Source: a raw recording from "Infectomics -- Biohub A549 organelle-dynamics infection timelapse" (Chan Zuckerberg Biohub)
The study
The archive films live A549 human lung adenocarcinoma cells carrying fluorescent organelle reporters and a viral-infection biosensor, in 3D over time on the Mantis light-sheet and label-free microscope, uninfected or infected with Zika or Dengue virus. With this marker, nine fields each were filmed for Zika (well B2) and uninfected control (well A2).

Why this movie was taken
It is one field of the Zika set (MOI 5), not chosen for what it shows. Virus was added before filming. Top panel: fluorescence, green = TOMM20 (mitochondria), magenta = mCherry infection sensor. From general knowledge, not the record, such sensors are anchored in the endoplasmic reticulum and move into the nucleus once the viral protease cuts them. Bottom panel: label-free phase, same field, one plane. 55 frames, 30 min apart, 3 to 30 h after infection (taking the archive's 'hours post perturbation' as the first frame); 0.186 µm per pixel. Fluorescence is a projection that may not span the whole cell depth, shown at gamma 0.7 with fixed contrast; the brightest parts can saturate. No correction for bleaching, drift or focus was added. Fields of one well may overlap.

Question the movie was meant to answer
Do the sensor's location, the mitochondria and the cells' shape change over these hours, and if so when and in which cells?

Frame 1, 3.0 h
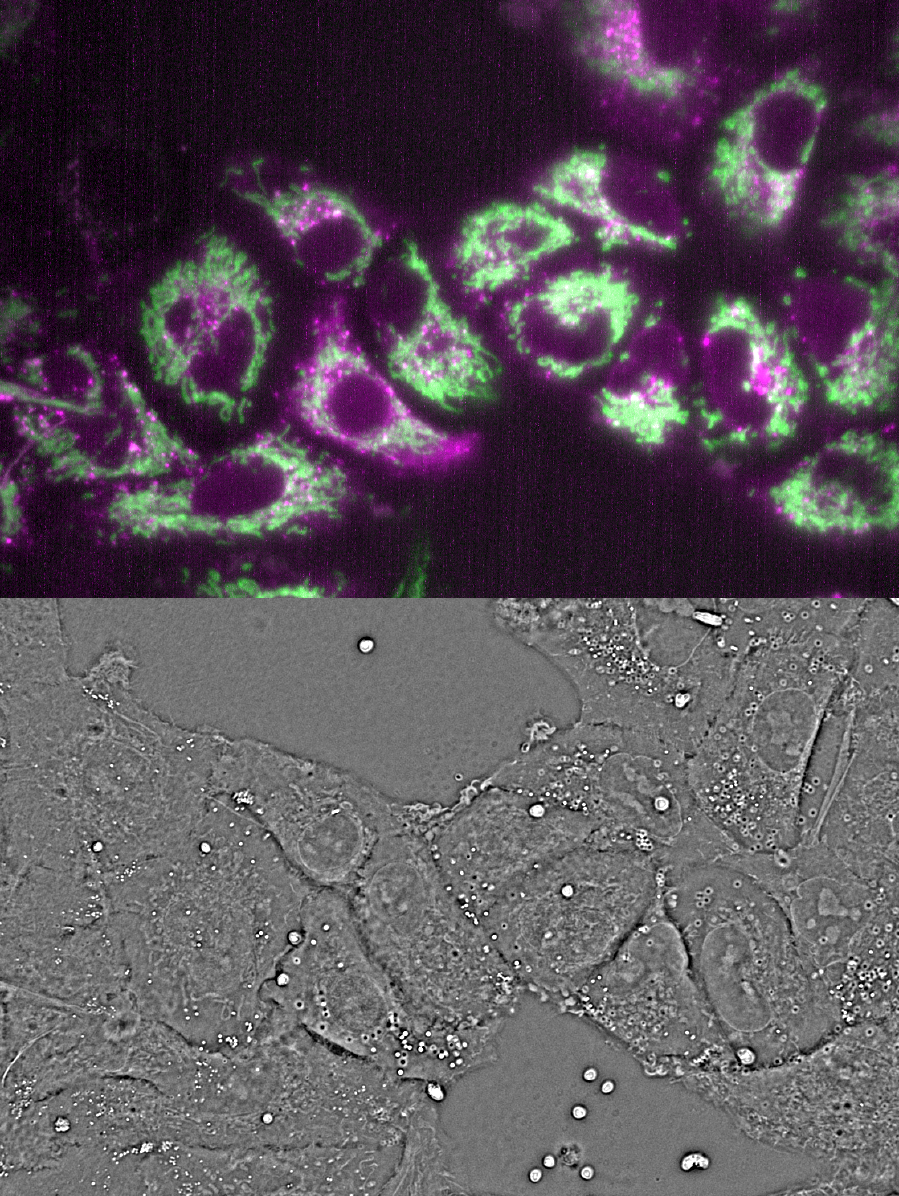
These A549 lung carcinoma cells form a loose epithelial sheet, joined along their borders and edging two cell-free gaps. Zika virus enters such cells by endocytosis, and its RNA genome is translated at the endoplasmic reticulum, where the viral protease NS2B-NS3 cuts the polyprotein and the virus remodels membrane for replication. The mCherry sensor probably exploits that protease: held at the ER until cleaved, it should then collect in the nucleus. TOMM20, in the outer mitochondrial membrane, shows whether the energy-producing network, which also hosts antiviral MAVS signalling, is reorganised.

At 3 h the cells look largely unperturbed, as expected if little protease has yet been made. Nearly every nucleus is darker for sensor than its surrounding cytoplasm; the faint nuclear haze in several cells may be out-of-focus light or a little free sensor, and is the baseline to beat. Sensor also gathers in perinuclear puncta, possibly lysosomes, where mCherry survives degradation, and one cell carries it brightly into a tail beside the lower gap. Mitochondria form threads and dense meshes around nuclei, often heaped on one side. The cells are spread flat, with intact nuclear outlines, visible nucleoli, and refractile granules, probably lipid droplets or vesicles. Which cells are infected cannot yet be told.

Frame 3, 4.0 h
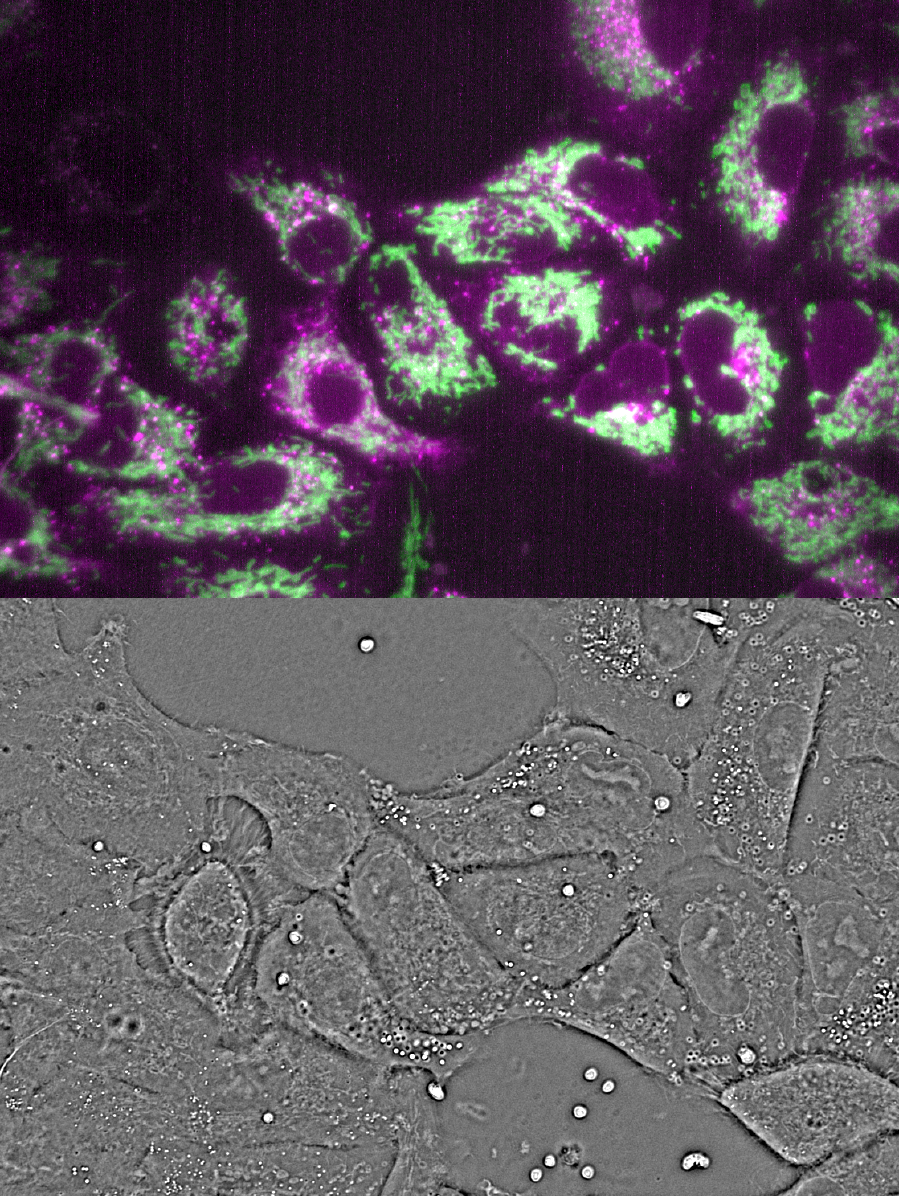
Two cells have pulled in and become taller within the last half hour, most likely entering mitosis rather than responding to virus. The large cell left of the sensor-bright one was still spread at 3.5 h; by 4.0 h it is a compact oval ringed by retraction fibres, the actin-rich threads left attached as the margin withdraws. Its nuclear outline is no longer distinct, and its mitochondria are short and scattered. In other dividing cells, Drp1-driven fission does this before mitochondria are shared out. The cell right of the lower gap also contracts, and mitochondria now cover most of its former nuclear zone. Early death or detachment could look similar; two daughters would settle it.

Elsewhere the sheet keeps moving: two cells bordering the upper gap draw together, and the sensor-filled tail shortens and dims. Sensor still stays out of nuclei beyond the baseline haze, so there is no sign of protease cleavage yet, and most mitochondrial networks stay extended.

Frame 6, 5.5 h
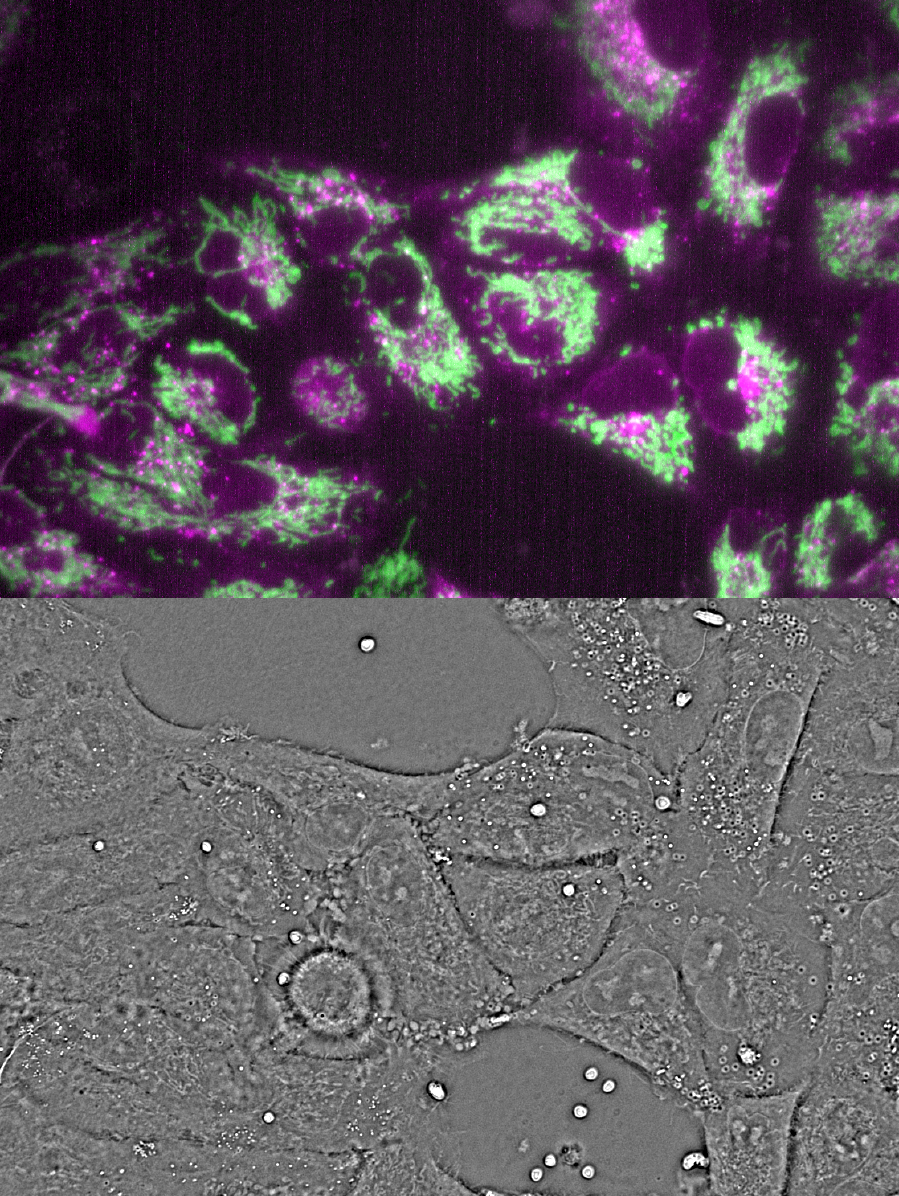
Both contracted cells have divided, which settles the earlier question in favour of mitosis over death. Each had become a pair of compact daughters by 4.5 h, and these then flattened back into the sheet. As they respread, their nuclear zones cleared again, and mitochondria that had been short and scattered became threads arching around the nuclei. Renewed fusion after Drp1-driven fission, along with transport on rebuilt microtubules, probably explains this. At least these two cells can still finish division in a virus-exposed culture, though whether either is infected is unknown.

The sensor-bright cell now appears to be taking its turn: still spread at 5.0 h with its margin pulling in, it has rounded into a ball by 5.5 h, losing its tail. Its nuclear outline is gone, so sensor spread across the ball is better explained by mitotic mixing than by cleavage; daughters would confirm it. Interphase nuclei elsewhere remain at baseline, giving no sign of protease activity yet.

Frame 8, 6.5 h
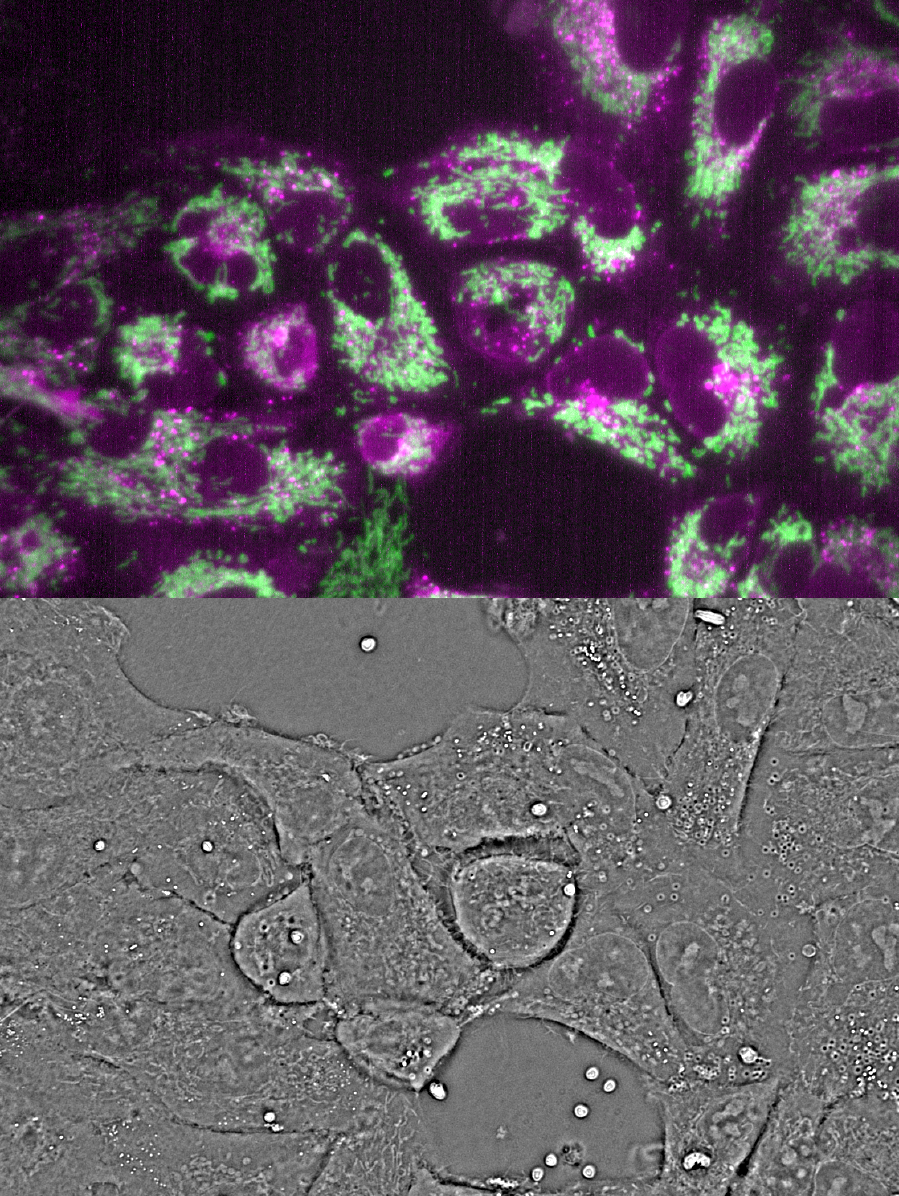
The sensor-bright cell completes its division, confirming that its rounding and the spread of sensor at 5.5 h were mitotic. By 6.0 h two compact daughters, both inheriting sensor and mitochondria, sit apart, one beside the lower gap. By 6.5 h they are flattening into angular cells that reattach to their neighbours, and nuclear zones are emerging from the mixed cytoplasm. The gap-side daughter's nucleus still carries more sensor than most nuclei, though less than its surrounding rim. Bright ER above and below the nucleus in a still-thick cell probably explains this, but sensor released by cleavage cannot be excluded; haze that persists or strengthens after flattening would favour cleavage.

A fourth cell, between the two gaps, probably now enters mitosis: spread at 6.0 h, by 6.5 h it has pulled into a dome with a sharp margin, and mitochondria and sensor puncta scatter across its former nuclear zone. Elsewhere, interphase nuclei remain near baseline and mitochondria mostly keep their networks.

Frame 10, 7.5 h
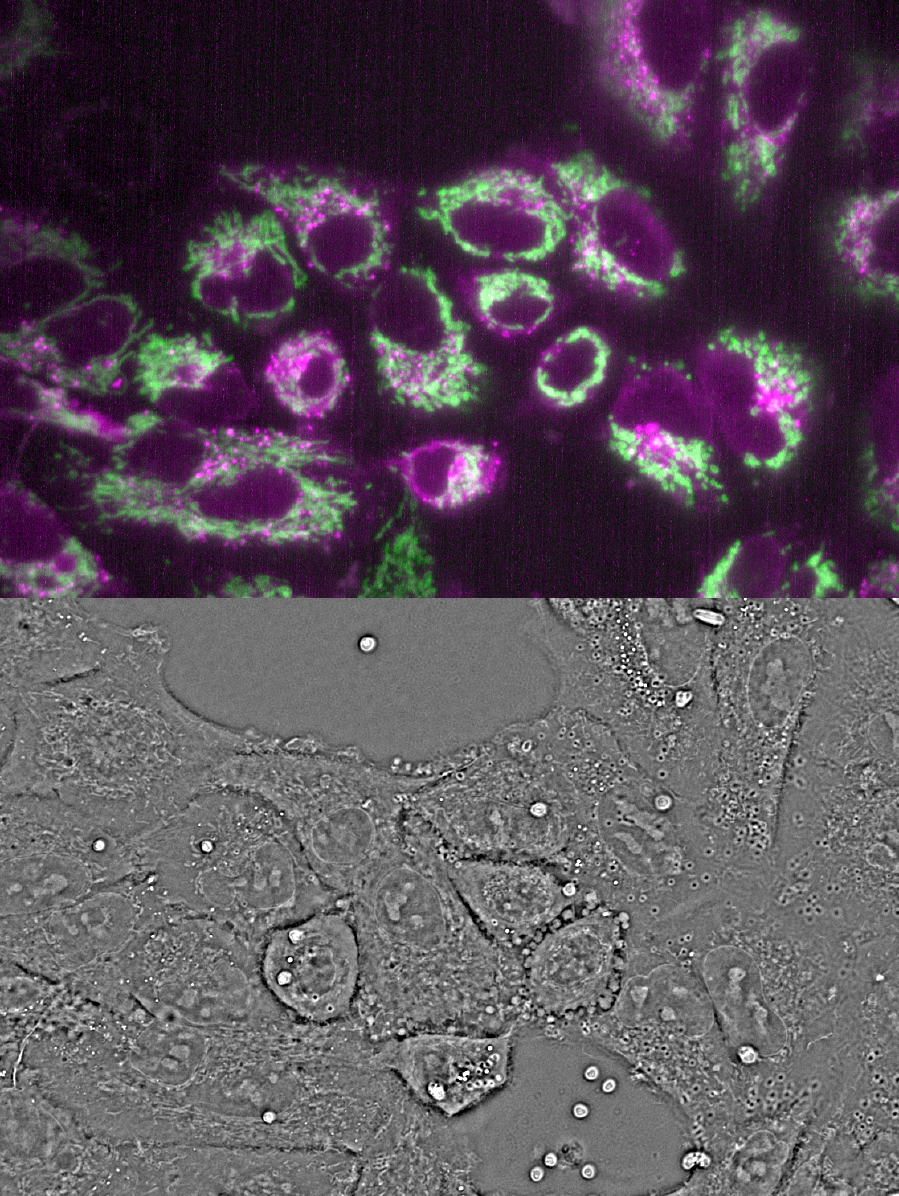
The fourth cell has completed its division, confirming the mitosis suspected at 6.5 h. Two compact daughters have formed by 7.0 h, with mitochondria still short and scattered. By 7.5 h a dark nuclear zone has emerged in each, closely ringed by mitochondria, as organelles are probably drawn back around the rebuilt nucleus by microtubules. The daughter nearer the lower gap remains thick-edged and beaded with small blebs, whereas its sister is becoming angular and rejoining the sheet; early death is less likely while its mitochondrial ring stays continuous.

The gap-side daughter of the sensor-bright cell now holds a clearer nucleus inside a bright perinuclear rim. The haze has weakened as the cell settles, which argues against cleavage, although nuclei look sharper across the field, so a focus shift may contribute. No nucleus yet outshines its cytoplasm.

The sheet also shifts relative to stationary specks, suggesting collective migration if those specks are stuck to the glass.

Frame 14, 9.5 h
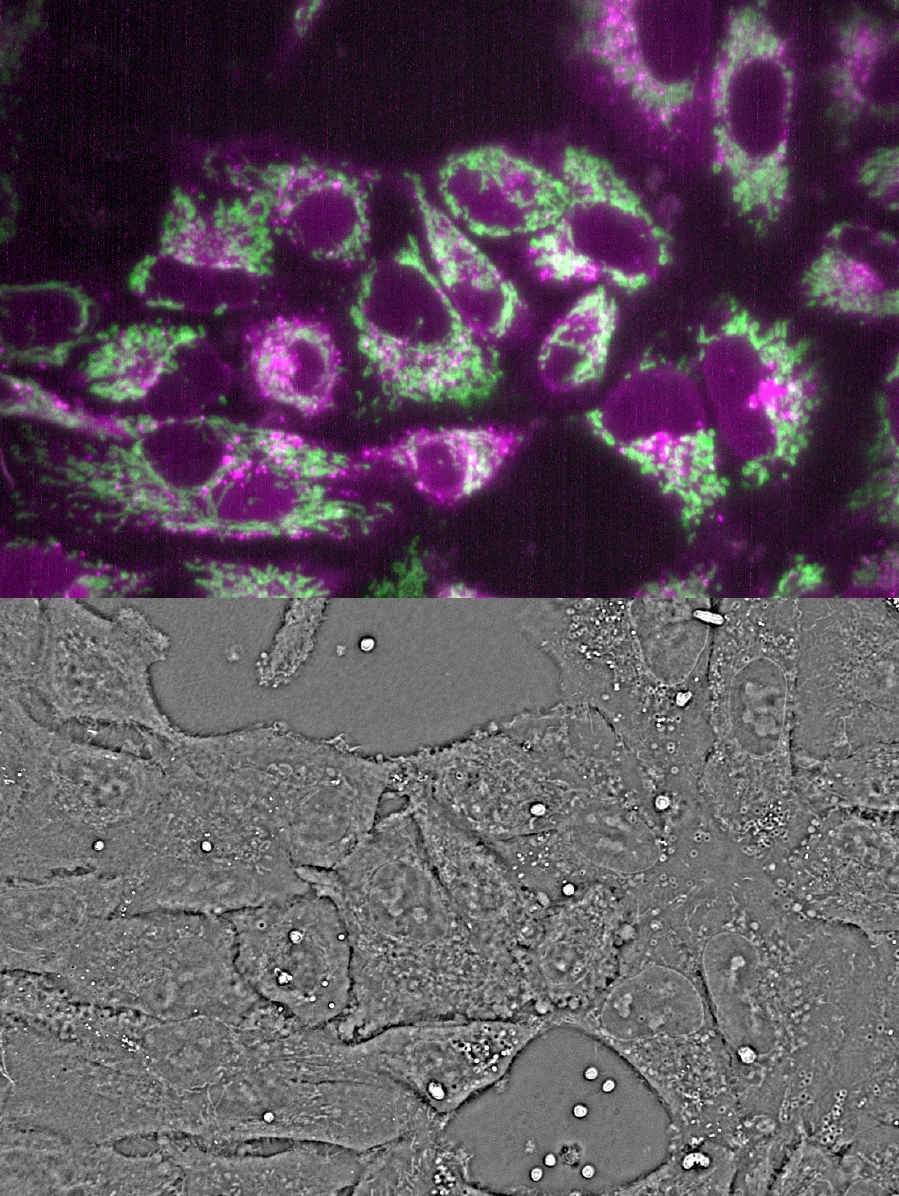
The daughters of the fourth division re-enter interphase: both spread and reopen their mitochondrial networks. The blebbing daughter loses most of its beads by 8.5 h and rejoins the sheet, so early death now looks unlikely. Each tight perinuclear ring of TOMM20 loosens from 8.0 h into short threads, some crossing the nuclear zone, and its sister elongates into a wedge between neighbours. Rebuilt adhesions and microtubules probably pull the cytoplasm outward.

Proliferation continues around them. A fifth cell, beside the upper gap, rounds by 8.0 h, divides by 8.5 h and has respread by 9.5 h. It carries barely detectable sensor or TOMM20, so the biosensor may not reveal infection in such cells. Another cell, at the right edge, is a ball on long retraction fibres at 9.0 h and a beaded, respreading body by 9.5 h, so it probably divides too.

The sensor-bright daughters also flatten, the gap-side one extending along the gap's rim. Another cell pushes a mitochondria-bearing process into the upper gap.

Sensor remains brighter around nuclei than within them. The paired large nuclei right of the lower gap have a smooth haze that does not clearly rise, so cleavage remains undetected.

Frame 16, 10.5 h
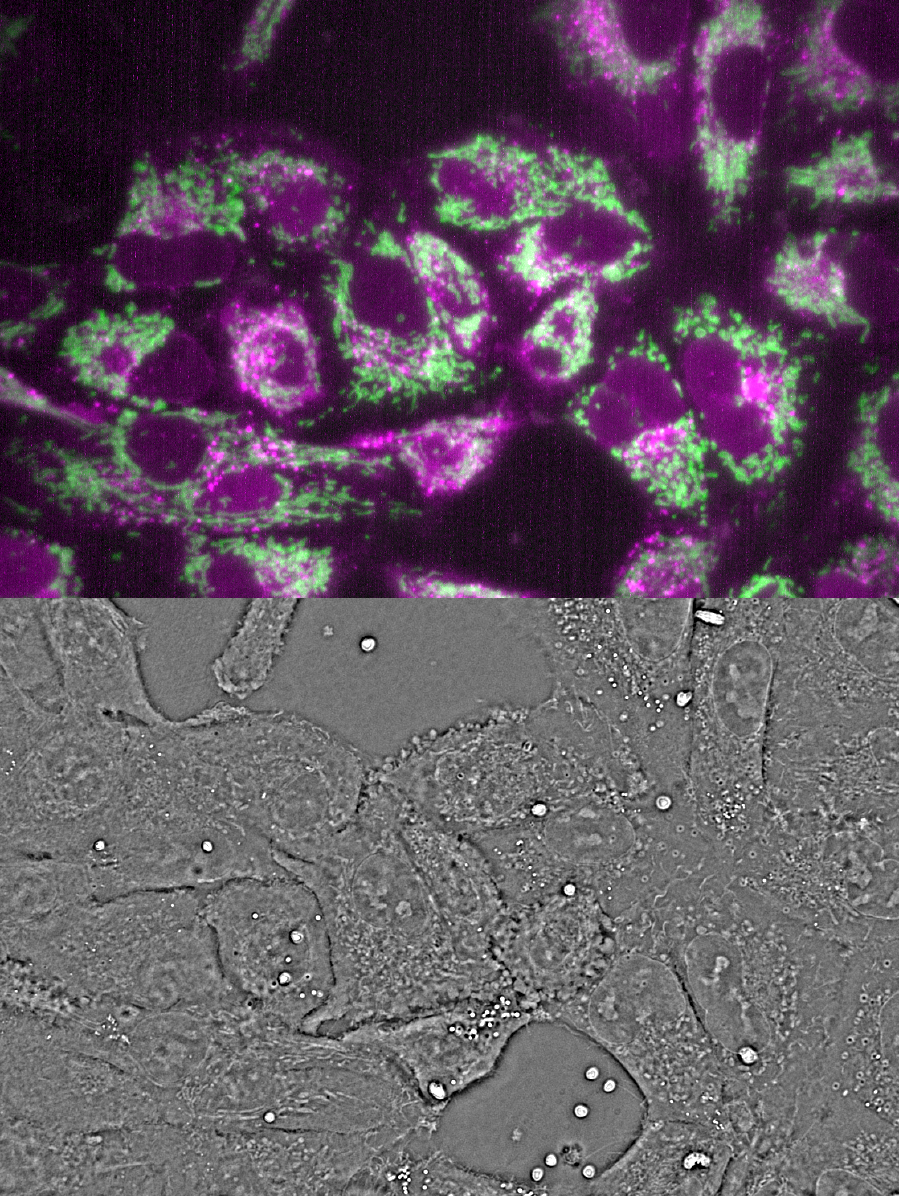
Between 9.5 and 10.5 h the cells remodel their organelles and edges, without another visible mitosis and with no clear sensor release. In the right-hand large cell beside the lower gap, the nucleus again curves around the dense sensor mass at its flank. The same nucleus was already notched by this mass between 3.5 and 6.0 h and only looked straighter near 8.5 to 9.5 h. Such early denting is more easily explained by a crowded Golgi, centrosome or lysosome cluster than by a Zika replication compartment, so by itself it does not mark this cell as infected. Mitochondria in it and its neighbour look like short rods and small rings, suggesting fission or mild swelling. Nuclear haze in the pair does not visibly rise.

The blebbing daughter of the fourth division is beaded around most of its margin again, so its earlier recovery was incomplete. Its TOMM20 network still surrounds a nuclear zone, which argues against advanced death. Its wedge-shaped sister retracts its long tip into a compact oval. A cell at the upper gap also develops a beaded edge, probably from cortical contractility, while the sheet keeps sliding past the stationary specks.

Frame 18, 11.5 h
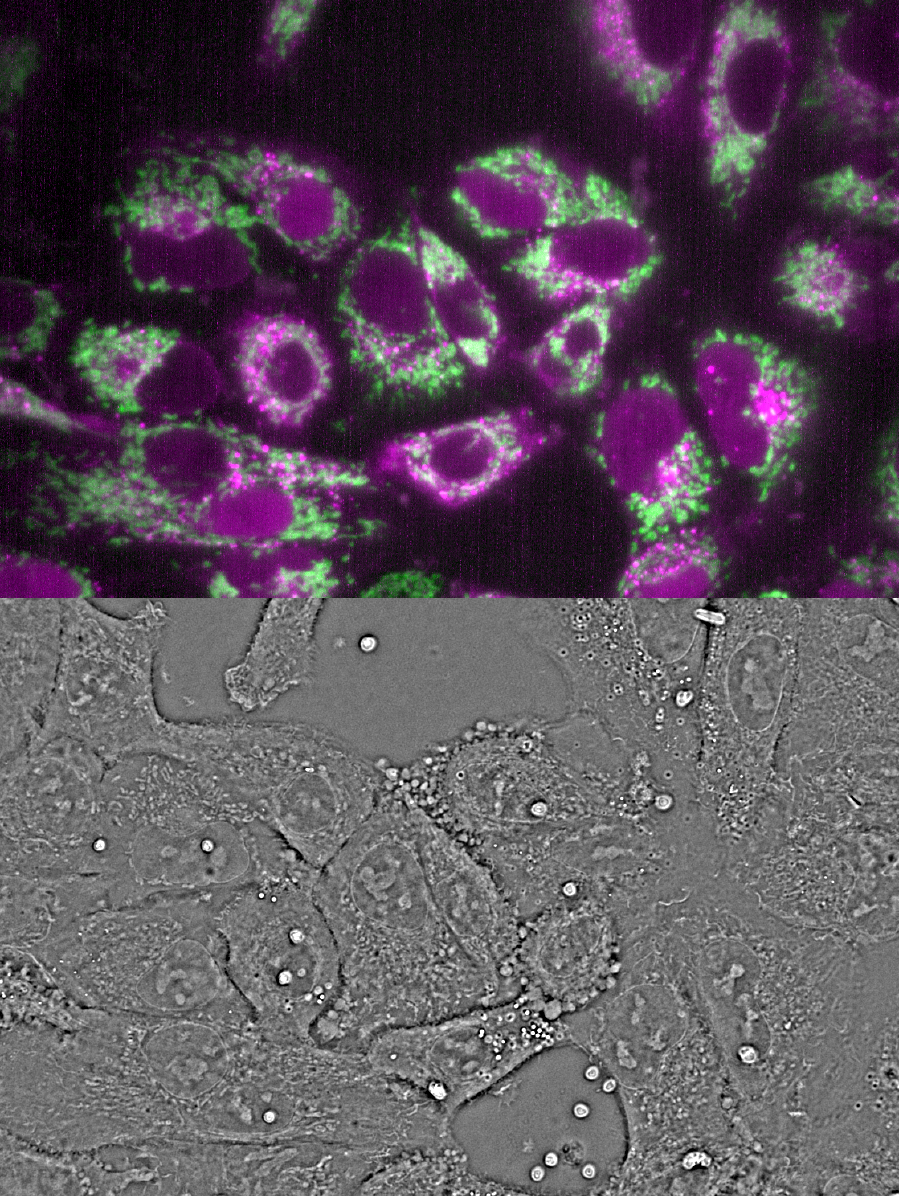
The first candidates for nuclear sensor release now stand out, though a change of focal level inflates the effect. By 11.5 h, smooth mCherry fills several nuclei and exceeds parts of their surrounding cytoplasm, most strongly in the lower spindle-shaped cell left of the lower gap, and also in the large pair to the gap's right and the two cells beside the upper gap. Mitochondria overlying many nuclei have disappeared from view and nuclear outlines are sharper, so part of the rise is probably optical. Yet the sensor-bright daughters keep nuclei darker than their rims and some other nuclei stay dim, which fits early NS2B-NS3 cleavage in only some cells. Continued filling would support this.

The upper-gap cell contracts while its beaded edge grows into clusters of blebs, probably where actomyosin pressure detaches membrane from cortex. Its nucleus, nucleoli and mitochondrial network persist, so death is not evident. The fourth division's beaded daughter still blebs, and neighbouring cells narrow the lower gap.

